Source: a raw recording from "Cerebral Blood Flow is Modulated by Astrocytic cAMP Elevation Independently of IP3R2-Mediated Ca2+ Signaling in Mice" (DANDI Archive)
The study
The authors ask whether raising cAMP in astrocytes, cells that wrap the brain's blood vessels, changes vessel diameter, and whether this needs calcium release through the IP3 receptor type 2 (IP3R2). bPAC, a bacterial enzyme that makes cAMP under blue light, was expressed in mouse cortical astrocytes by AAV.

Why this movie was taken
It is one of many recordings, in knockout and wild-type mice, with light pulses or startle; it was not chosen for what it shows. An awake female IP3R2 knockout, 14 weeks, with bPAC in astrocytes, is filmed over somatosensory cortex from above with a one-photon macroscope. A red astrocyte calcium indicator brightens as calcium rises; vessels are dark; single cells are not resolved. Left: fluorescence. Right: smoothed brightness change from the first 14 s (mid-grey none, white brighter, black dimmer; -20% to +20%). Blue light is on from 14.2 to 15.2 s; the even flash then is light leaking into the camera. The clip is an excerpt, 0 to 89.4 s, 150 frames 0.6 s apart, each averaging 3 raw frames. Motion and bleaching are uncorrected; blood volume, movement and bleaching also change brightness. Spatial scale not recorded.

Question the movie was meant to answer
Without IP3R2, does astrocyte calcium signal or vessel appearance change after the blue-light pulse, and if so when and where?

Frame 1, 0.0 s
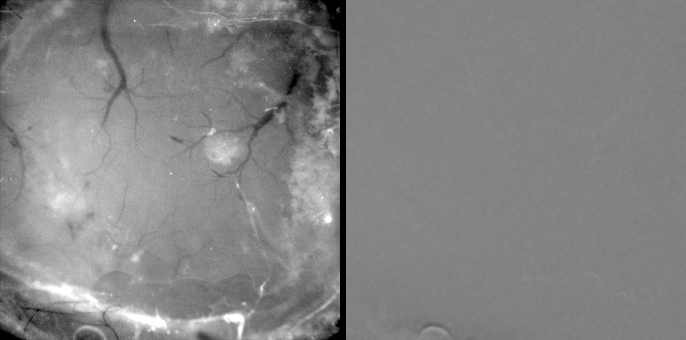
Astrocytes in the somatosensory cortex of this awake mouse are at rest before the light pulse, and they are supplied by the surface vessels seen from above. Two large vessels taper into fine branches over the cortex, dark because haemoglobin absorbs light; whether they are arteries or veins cannot be settled from this frame. The diffuse glow between them is pooled calcium-indicator signal from many astrocytes, and its brighter patches probably reflect uneven viral expression or tissue autofluorescence rather than local calcium activity.

In other work, astrocyte endfeet sheathe the brain's vessels and release substances that can dilate or constrict them. Noradrenaline and other transmitters normally raise astrocyte calcium largely through IP3R2 on the endoplasmic reticulum. This knockout lacks that route, though calcium entry across the membrane and other stores remain. Blue light will make bPAC produce cAMP inside the astrocytes, testing whether cAMP can still alter calcium or vessel calibre. cAMP itself is not reported here.

The change map is almost uniformly neutral, so astrocyte calcium and blood volume sit close to their pre-stimulus average. The faint paired edges near the window margin suggest slight movement rather than a cellular response.

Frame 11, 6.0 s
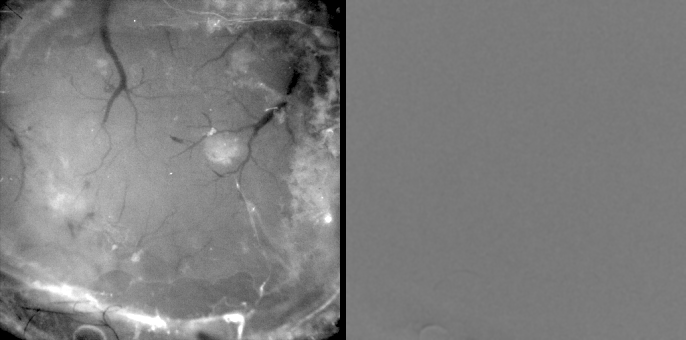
The astrocytes stay at rest over these six seconds, with no pooled calcium rise and no lasting change in the surface vessels, whose trunks and fine branches keep the same outlines. The whole cortex brightens and dims together by a percent or so, without starting in one place or spreading. That pattern fits slight blood-volume change, drifting illumination or bleaching better than astrocyte calcium signalling, and it sets the size a later response must exceed.

Both large vessels darken together against the tissue near 1.2 s and again near 4.8 s, by only about 0.3 to 0.4%, then recover. A little more absorbing blood would do this in both at once; it is too brief and weak to call dilation. Small calcium events in single astrocytes or their fine processes could still be occurring, because this view averages many cells. The quiet baseline also cannot show what losing IP3R2 does, since bPAC has not yet been driven by light.

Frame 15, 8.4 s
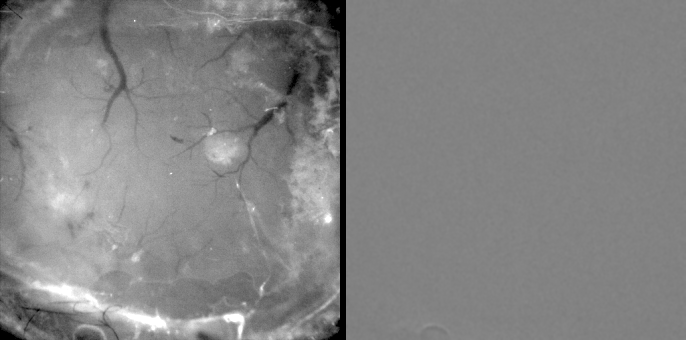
The astrocytes remain at rest, still before the light pulse, and no local calcium rise appears anywhere in the cortex. The whole field shifts from slightly below its baseline average to slightly above it, a change of a percent or so, nearly everywhere at once. A calcium wave passing between astrocytes should start somewhere and spread, so a shared cause such as illumination or blood volume remains more likely.

Both large vessels turn faintly lighter than the tissue together at 7.2 s, by about half a percent, the reverse of their earlier brief darkening, and have almost faded by 8.4 s. In awake mice, arterioles show slow spontaneous changes in calibre, called vasomotion, and slightly less blood in a vessel would absorb less light. A sideways shift of the brain is a poorer explanation, because the trunks lighten along their full width without paired bright and dark edges. With no lasting change in either vessel's outline, neither constriction nor dilation can be claimed.

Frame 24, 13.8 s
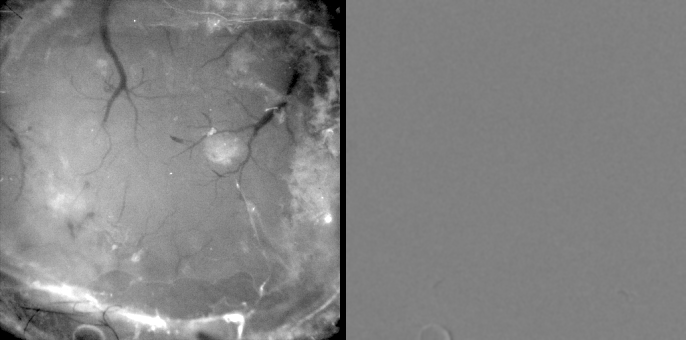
The astrocytes and surface vessels finish the pre-light period without a detectable response. Over these last five seconds the pooled calcium signal stays within about a percent of its average, the small dips and recoveries involve the whole cortex at once, and both large vessels and their branches keep their outlines. The arc near the window margin fades and returns, most likely because the brain or window shifts slightly, so similar paired edges after the pulse should not be read as vessel movement.

This steadiness shows only that calcium is not changing much across the population; its resting concentration cannot be read from brightness. In other work bPAC has low activity in the dark and makes cAMP within seconds of blue light, so astrocyte cAMP is probably still near its resting level. A response to the coming pulse would have to outlast the light-leak flash and exceed these small shared fluctuations.

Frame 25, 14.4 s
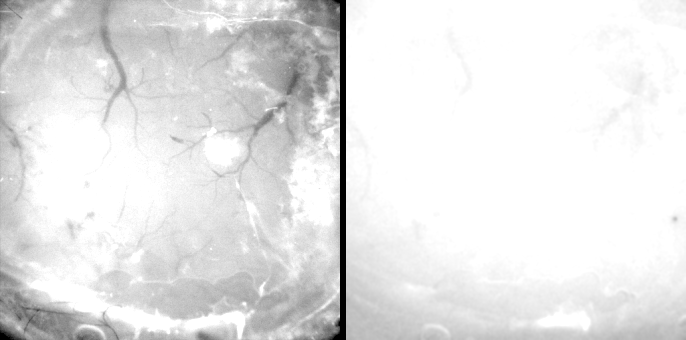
The astrocytes are now under blue light, so bPAC should be starting to convert their ATP into cAMP, but their calcium cannot be read during the pulse. The whole cortex jumps past the top of the change scale within one frame, with no starting point and no spread, as expected from light leaking into the camera. Astrocyte calcium released from stores or passed from cell to cell normally takes seconds to build and travel.

The large vessels keep their outlines and branching, so no change in calibre is visible yet. Their trunks brighten a little less than the surrounding cortex, probably because haemoglobin absorbs blue light strongly; this should not be taken as dilation. The weaker rise toward the window margin probably reflects how the light is distributed, not where bPAC is expressed. Any effect of cAMP without IP3R2 must be judged after the light goes off.

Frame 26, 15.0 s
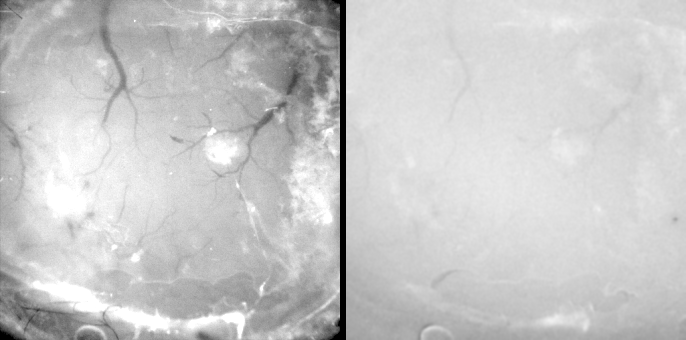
The astrocytes reach the end of the blue-light pulse with bPAC probably still making cAMP, because cAMP made during the pulse should outlast the light, but a calcium response still cannot be separated from the flash. The excess brightness drops sharply across the whole cortex in one 0.6 s step. That is too fast and too uniform for cells pumping calcium back into stores or out across the membrane. This frame probably averages moments before and after the light goes off, so the remaining rise is best read as leftover leak. The slightly brighter patch beside the large branching vessel could reflect uneven light or local fluorescence, and is not yet evidence of calcium release.

The vessels keep their outlines, and their trunks again brighten less than the tissue around them, so this contrast does not show dilation. The arc near the window margin is back, consistent with slight movement. The next frames, free of blue light, are the first fair test.

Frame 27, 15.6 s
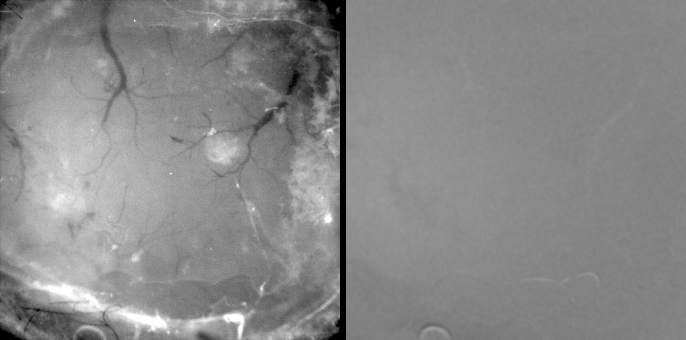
The cortex comes out of the light pulse already brightening. In this first frame free of blue light the pooled signal averages about 1.5% above baseline, but the side away from the large branching vessel is near 3%, well beyond any pre-pulse fluctuation, while tissue near that vessel is only about 1% up. Leaked light was nearly even across the two sides a moment ago, so this lopsided pattern is not leftover leak. It has no sharp local source or spreading front. The bright patch beside the vessel has lost its excess along with the flash, so that excess was leaked light over an uneven background, not calcium release.

bPAC has probably raised astrocyte cAMP by now, as in other work cAMP outlasts the light by seconds or longer. An early calcium rise through membrane entry or stores other than IP3R2 would fit, but so would less absorbing blood.

The large branching vessel is faintly lighter along its trunk, about as much as at 7.2 s. Its outline is unchanged, so no constriction or dilation can be claimed.

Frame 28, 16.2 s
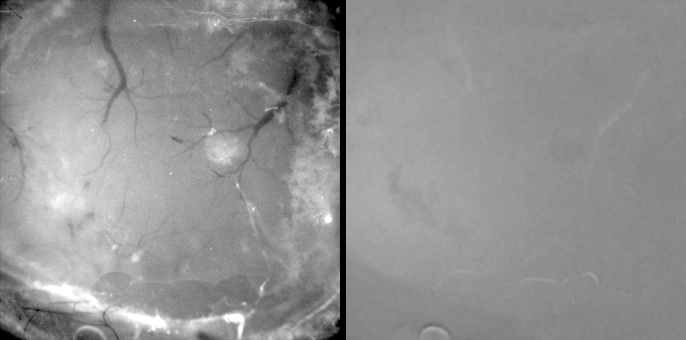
The cortex is in a real response: about a second after the blue light ended, the pooled signal averages a little over 3% above baseline, several times the pre-pulse fluctuations, continuing the rise already under way at 15.6 s. It reaches about 5 to 6% on the side away from the large branching vessel and about 2% beside it, with no visible spreading front.

A cAMP-driven calcium rise through membrane entry or non-IP3R2 stores could do this across many astrocytes at once. Some red indicators also brighten under blue light without calcium, but in R-GECO1 that effect halves within about a second (PMC3586699), so a signal still growing after the light fits it poorly. Falling blood volume would also unmask fluorescence, and both large trunks are lighter than the tissue around them, about twice as much as before the pulse. Their outlines have not visibly changed, so constriction remains a guess.

Two patches of bright resting fluorescence, one beside the branching vessel, rise less than their surroundings, probably because much of their glow does not report calcium.

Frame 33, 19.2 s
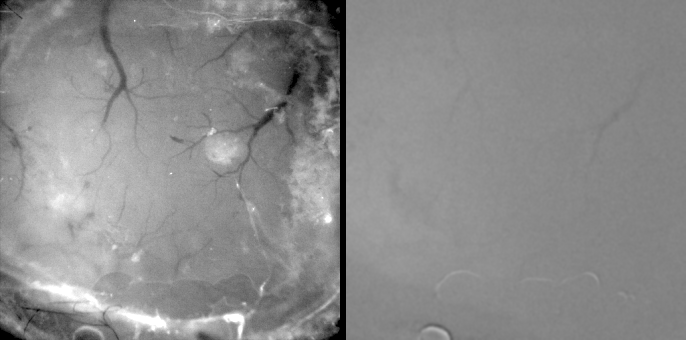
The cortex's rise looks like a brief transient: it holds at 3.5 to 4% above baseline from 16.8 to 18 s, near 6% away from the large branching vessel and 2.5% beside it, without a moving front, then falls to about 2% by 19.2 s. A short calcium rise across many astrocytes, drawing on membrane entry or stores other than IP3R2, would fit.

The vessels may be shifting to a second phase. The trunk of the branching vessel goes from lighter than the surrounding tissue to neutral by about 18.0 s, then darker from 18.6 s, and fine branches of the other vessel darken by 19.2 s. The branching trunk is then about 1% darker than its tissue, roughly twice its deepest darkening before the pulse. More absorbing blood, as in early dilation, would do this and help dim the tissue, so the falling signal need not all be calcium clearance. cAMP acting through endfeet or arousal from the flash could drive it, and blue light alone dilates arterioles in mice without light-sensitive proteins (PMC5290324). The trunk keeps its width and stays near its own baseline brightness while the tissue is above it, so dilation remains unproven.

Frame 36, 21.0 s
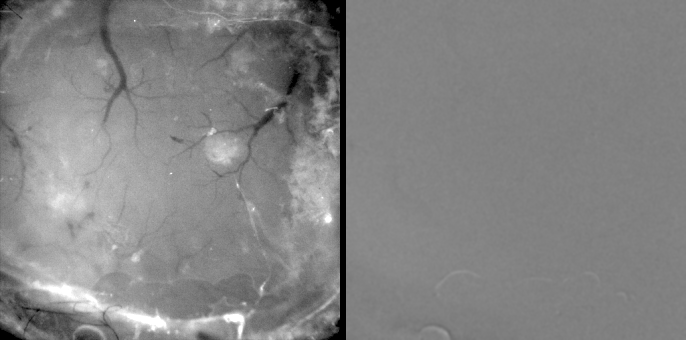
The cortex ends its brief response here: the pooled astrocyte signal falls from a few percent above baseline to almost neutral by 21.0 s, about six seconds after the blue light ended. The fall is smooth and broad, and the side away from the large branching vessel, which rose most, keeps its slight excess longest. If calcium caused the rise, astrocytes are probably now pumping it out across the membrane or back into stores, which does not require IP3R2.

The vessels do not sustain the darkening I suggested might be a second phase. It fades along the branching trunk by about 20.4 s, and along the other vessel's trunk and branches by 21.0 s, with outlines unchanged. Some of it may only have been vessels brightening less than the tissue around them. Because they lose this darkness while the tissue dims, large-vessel dilation is a weaker explanation for the fall, though capillary blood volume could still contribute.

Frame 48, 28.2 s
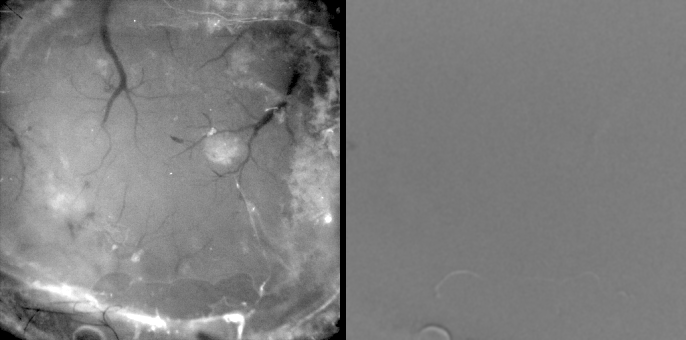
The cortex gives a small second rise here. After the dip at 21.0 s the pooled signal climbs again to about 1.5% at 22.2 s, near 2% on the side away from the large branching vessel and 1% beside it, repeating the uneven pattern of the first rise. It is nearly neutral by 23.4 s and drifts to about half a percent to a percent below baseline from 25.8 s.

The shared pattern suggests the same process briefly returned, perhaps astrocyte calcium. But both large trunks also turn lighter than the tissue during the rebound, as they did in the first rise, so less absorbing blood could explain part of each. The later dimming is broad and has no source, so bleaching or slightly more capillary blood could cause it; it does not show calcium falling below rest.

A small dark spot grows and persists beside the vessel at the cortex's outer edge, away from the branching vessel. Local blood volume may be rising there, though movement at the edge could do the same. The large vessels keep their outlines, so sustained dilation remains unproven.

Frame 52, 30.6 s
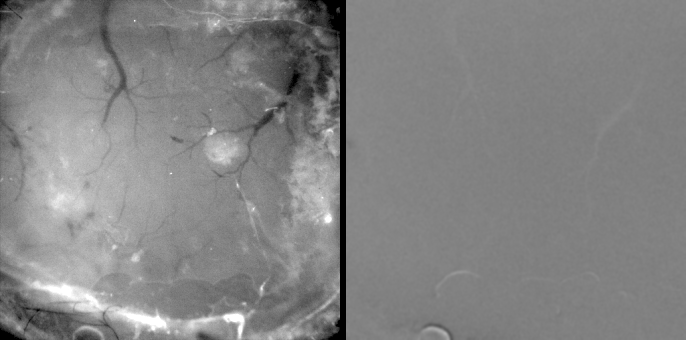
The cortex's vessels probably lose a little absorbing blood again here. Both large trunks and the vessel at the outer edge turn lighter by 29.4 s, while the tissue is still slightly dim; by 30.0 s the tissue is back near baseline, and it stays there at 30.6 s as the lightening begins to fade. Vessels changing slightly before the tissue points to blood volume more than to astrocyte calcium. Because the dimming reverses, bleaching alone cannot explain it, as I had allowed at 28.2 s.

Clear trunk lightening has now appeared near 7, 16, 22 and 30 s, at uneven gaps of about six to nine seconds, and first before the light. Slow vasomotion near 0.1 Hz, known from awake mice, would fit, though four episodes are few. Since the light the swings are nearly twice the size of the one at 7 s, so arousal or an after-effect of the pulse may be enlarging them. The first post-light tissue rise was larger still, so a calcium or light-driven part remains possible. The dark edge spot persists, and vessel outlines are unchanged.

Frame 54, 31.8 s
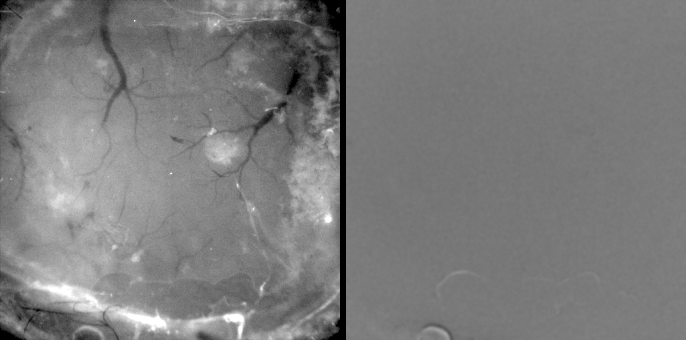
The cortex's vessels probably regain the little blood they had lost, ending the brief lightening. The trunk farther from the bright round patch is nearly neutral by 31.2 s, the one beside the patch is still slightly lighter then, and neither can be picked out at 31.8 s, while the surrounding tissue dims smoothly to about a percent below baseline. Vessels and tissue falling together fits returning blood volume, as in one vasomotion cycle, better than astrocytes clearing calcium.

The dark spot beside the outer-edge vessel, which I described as persisting, loses about half its depth by 31.8 s. A local pool of blood may be draining, but a small shift at the cortex's edge explains its weakening equally well, so it does not show a lasting vascular response.

The vessels keep their outlines, and no local calcium source appears. Some sixteen seconds after the light, the tissue is back within about the size of the pre-pulse fluctuations, although the trunk swing that has just ended was larger than any before the pulse.

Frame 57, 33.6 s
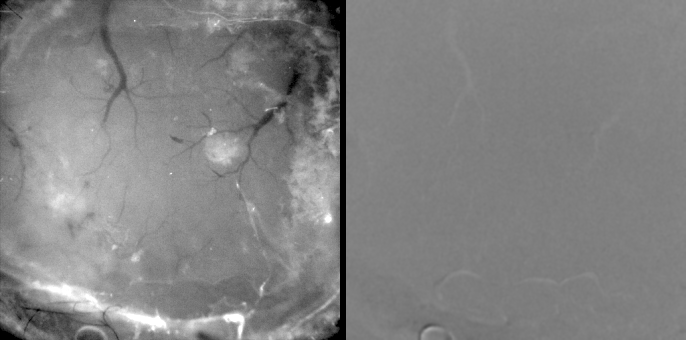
The cortex's vessels probably lose a little absorbing blood again. The lightening begins only about three seconds after the last one peaked, so the episodes are not evenly spaced; irregular vasomotion or arousal fits better than a regular cycle.

The large vessels are nearly invisible in the change map at 32.4 s. By 33.0 s both large trunks and the outer-edge vessel are lighter, the trunk farther from the bright round patch most plainly, down into its two main branches, and by 33.6 s all three stand out. Such a shared onset suggests a common influence on vascular tone. The tissue rises with them, from about a percent below baseline to neutral or just above, as less blood would allow. The scalloped edge near the window margin strengthens as the larger arc beside it weakens, so the margin is moving slightly, but the large vessels lighten along their full width and stay in place, so sideways movement is a poor explanation for them.

The rise has no local source or spreading front, and the vessel outlines are unchanged, so neither a second astrocyte calcium response nor constriction is shown.

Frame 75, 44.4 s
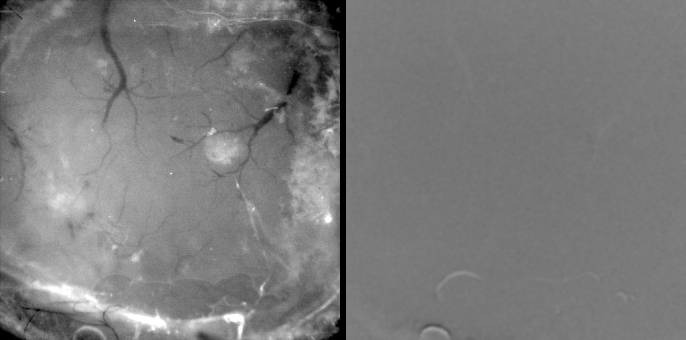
The cortex's vessels keep gaining and losing small amounts of absorbing blood, with no sustained response about thirty seconds after the light. The lightening of the large trunks is strongest near 34.8 s, with the tissue about a percent above baseline, and persists at 35.4 s. By 37.2 to 37.8 s both large vessels are faintly darker than the tissue, including branches of the one beside the bright round patch, and by 39.0 s the darkness has gone. They lighten weakly again at 40.8 s and 44.4 s. Because both vessels reverse together, a shared change in tone, through irregular vasomotion or arousal, would fit.

The scalloped edge near the window margin stays strong at 37.2 s after the trunk lightening has gone, and is weaker at 44.4 s when it returns, so movement at the margin does not follow the vessels.

The tissue ends about a percent below baseline. Bleaching or more capillary blood could cause this broad dimming, so it does not show falling astrocyte calcium. No local calcium source appears, and the vessels keep their outlines.

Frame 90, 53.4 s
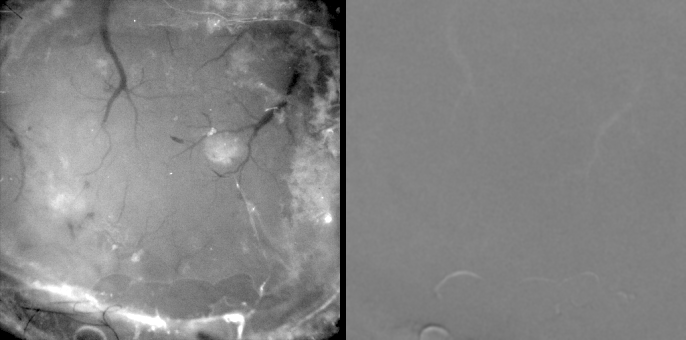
The cortex's vessels probably go through another slow gain and loss of absorbing blood, still without a lasting response nearly forty seconds after the light. Both large trunks are lighter at 45.6 s, fade, and cannot be picked out at 49.2 s, when the tissue is also dimmest, a percent or two below baseline. The trunks then lighten again, faintly from 50.4 s and clearly into their first branches by 53.4 s, as the tissue climbs to neutral or just above. This recovery means bleaching cannot be the main cause of the dimming, as I allowed at 44.4 s.

Vessels and tissue rising together fits less blood unmasking fluorescence, perhaps through irregular vasomotion or arousal. A shared calcium rise is not excluded, but would not by itself make the trunks stand out. The larger arc near the window margin stays while the trunks fade, although the fainter scalloped edge beside it strengthens at 53.4 s, so movement may contribute. Vessel outlines are unchanged and no local calcium source appears.

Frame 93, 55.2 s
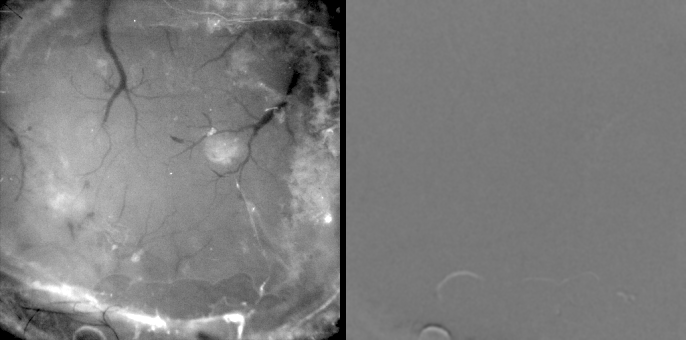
The cortex's vessels probably refill with the little absorbing blood they had lost, completing another brief cycle about forty seconds after the light. The lightening of both large trunks weakens by 54.0 s and is almost gone by 54.6 s, leaving only a trace along the trunk beside the bright round patch at 55.2 s. The tissue dims smoothly alongside, from neutral or just above to about a percent below baseline, as returning blood would allow. A shared fall in astrocyte calcium could add to the dimming, but would not by itself erase the trunks' contrast.

The arc near the window margin hardly changes, and the scalloped edge beside it outlasts the trunk lightening, so its strengthening at 53.4 s is weaker evidence that movement caused that lightening than I suggested. A small lasting displacement of the brain or window probably remains. With no local calcium source and unchanged vessel outlines, this is not a delayed response to cAMP.

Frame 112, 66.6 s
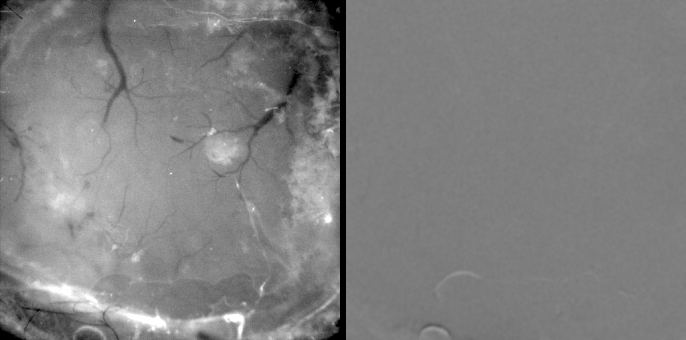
The cortex's vessels probably keep losing and regaining small amounts of absorbing blood, now in quicker succession and still without a sustained response about fifty seconds after the light. The large trunks lighten faintly at 57.0 s, more clearly at 61.2 s, more strongly beside the bright round patch, and most clearly in both at 64.8 s. They are nearly invisible at 58.8 and 63.0 s, when the tissue is about a percent or two below baseline. Arousal-linked changes in vessel tone or irregular vasomotion would fit.

By 66.6 s the trunks have almost faded while the tissue stays near neutral. The trunks tend to turn slightly ahead of the tissue: at 57.0 s they were already lightening while the tissue was still a percent dim. Such a lag of half a second or so, as blood volume in the fine vessels follows the large ones, could explain the mismatch without a separate calcium change, although one is not excluded. The arc near the window margin persists throughout, so slight displacement remains, but it does not follow the trunks. Vessel outlines are unchanged and no local calcium source appears.

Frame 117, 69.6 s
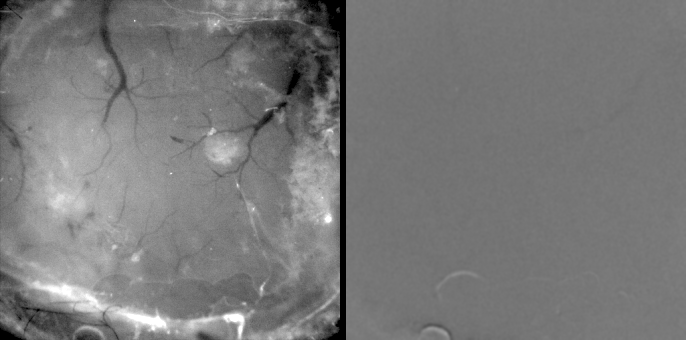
The cortex's vessels probably go from losing blood to holding slightly more than at baseline, still without a sustained response about 54 seconds after the light. The large trunks cannot be picked out at 67.8 to 68.4 s. By 69.0 s both are faintly darker than the surrounding tissue, and at 69.6 s a trace remains mainly along the trunk beside the bright round patch. The tissue dims smoothly meanwhile, from near neutral to a percent or two below baseline.

More absorbing haemoglobin would lower both signals, and the trunks more, as when vascular tone relaxes slightly. A shared fall in astrocyte calcium could add to the tissue dimming, but would not by itself darken the trunks relative to it. The darkening is as weak as before the pulse, and the arc near the window margin barely changes. With vessel outlines unchanged and no local calcium source, this shows neither dilation nor a delayed cAMP effect.

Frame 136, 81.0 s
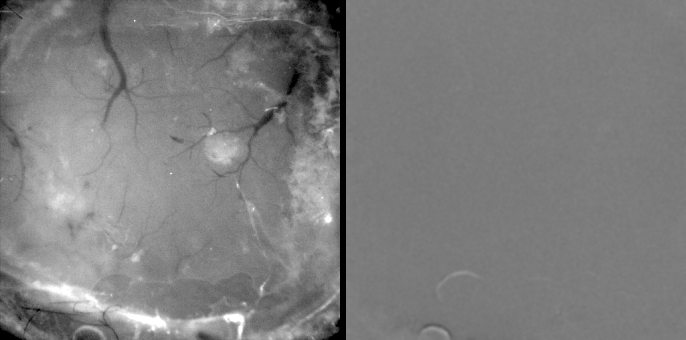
The cortex's vessels probably lose a little absorbing blood again after the slight gain at 69.6 s, still with no sustained response about 66 seconds after the light. The trunk beside the bright round patch turns from faintly darker to faintly lighter by 71.4 to 73.2 s, weakens, then lightens clearly from 78 s, when the other trunk is still almost neutral and joins only by 79.2 s. Both are almost lost by 81.0 s. The earlier change in one trunk suggests that tone varies partly vessel by vessel, as irregular vasomotion would allow, although the two usually rise and fall together.

The tissue wavers by about a percent and ends a little brighter, though still half a percent to a percent below baseline, as the trunks fade. As at 66.6 s, the tissue tends to follow the trunks with a short delay, so this mismatch need not mean a separate calcium change; capillary blood or illumination may also contribute. The vessels keep their outlines and no local calcium source appears, so a delayed cAMP effect remains unsupported.

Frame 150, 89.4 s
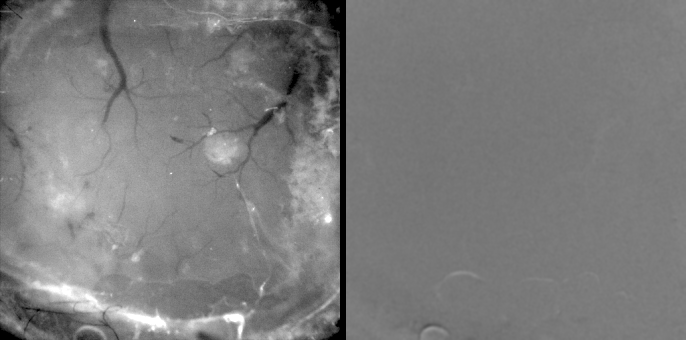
The cortex's vessels probably pass through another loss and regain of absorbing blood, with no late response by 74 seconds after the light. Both large trunks lighten faintly at 84.0 s and most clearly at 86.4 s, and by 88.2 s the lightening is lost as the tissue dims to a percent or two below baseline. The scalloped edge near the window margin strengthens with the trunks at 85.2 to 86.4 s but outlasts them, so the margin still moves slightly; the vessels themselves stay in place.

Without IP3R2, the clearest post-light change is the broad rise of a few percent from about 15.6 to 21 s, with a small rebound near 22 s. Two weaker changes also exceed the first 14 s: the trunks swing in brightness by nearly twice as much, and the tissue settles about a percent below baseline, which bleaching or slightly more blood could explain. Astrocyte calcium, blood volume and arousal could each contribute to the main rise, and a single trial without a light-only control cannot assign it to cAMP. No calcium source or lasting change in vessel outline appears, though small calibre changes could escape this view.

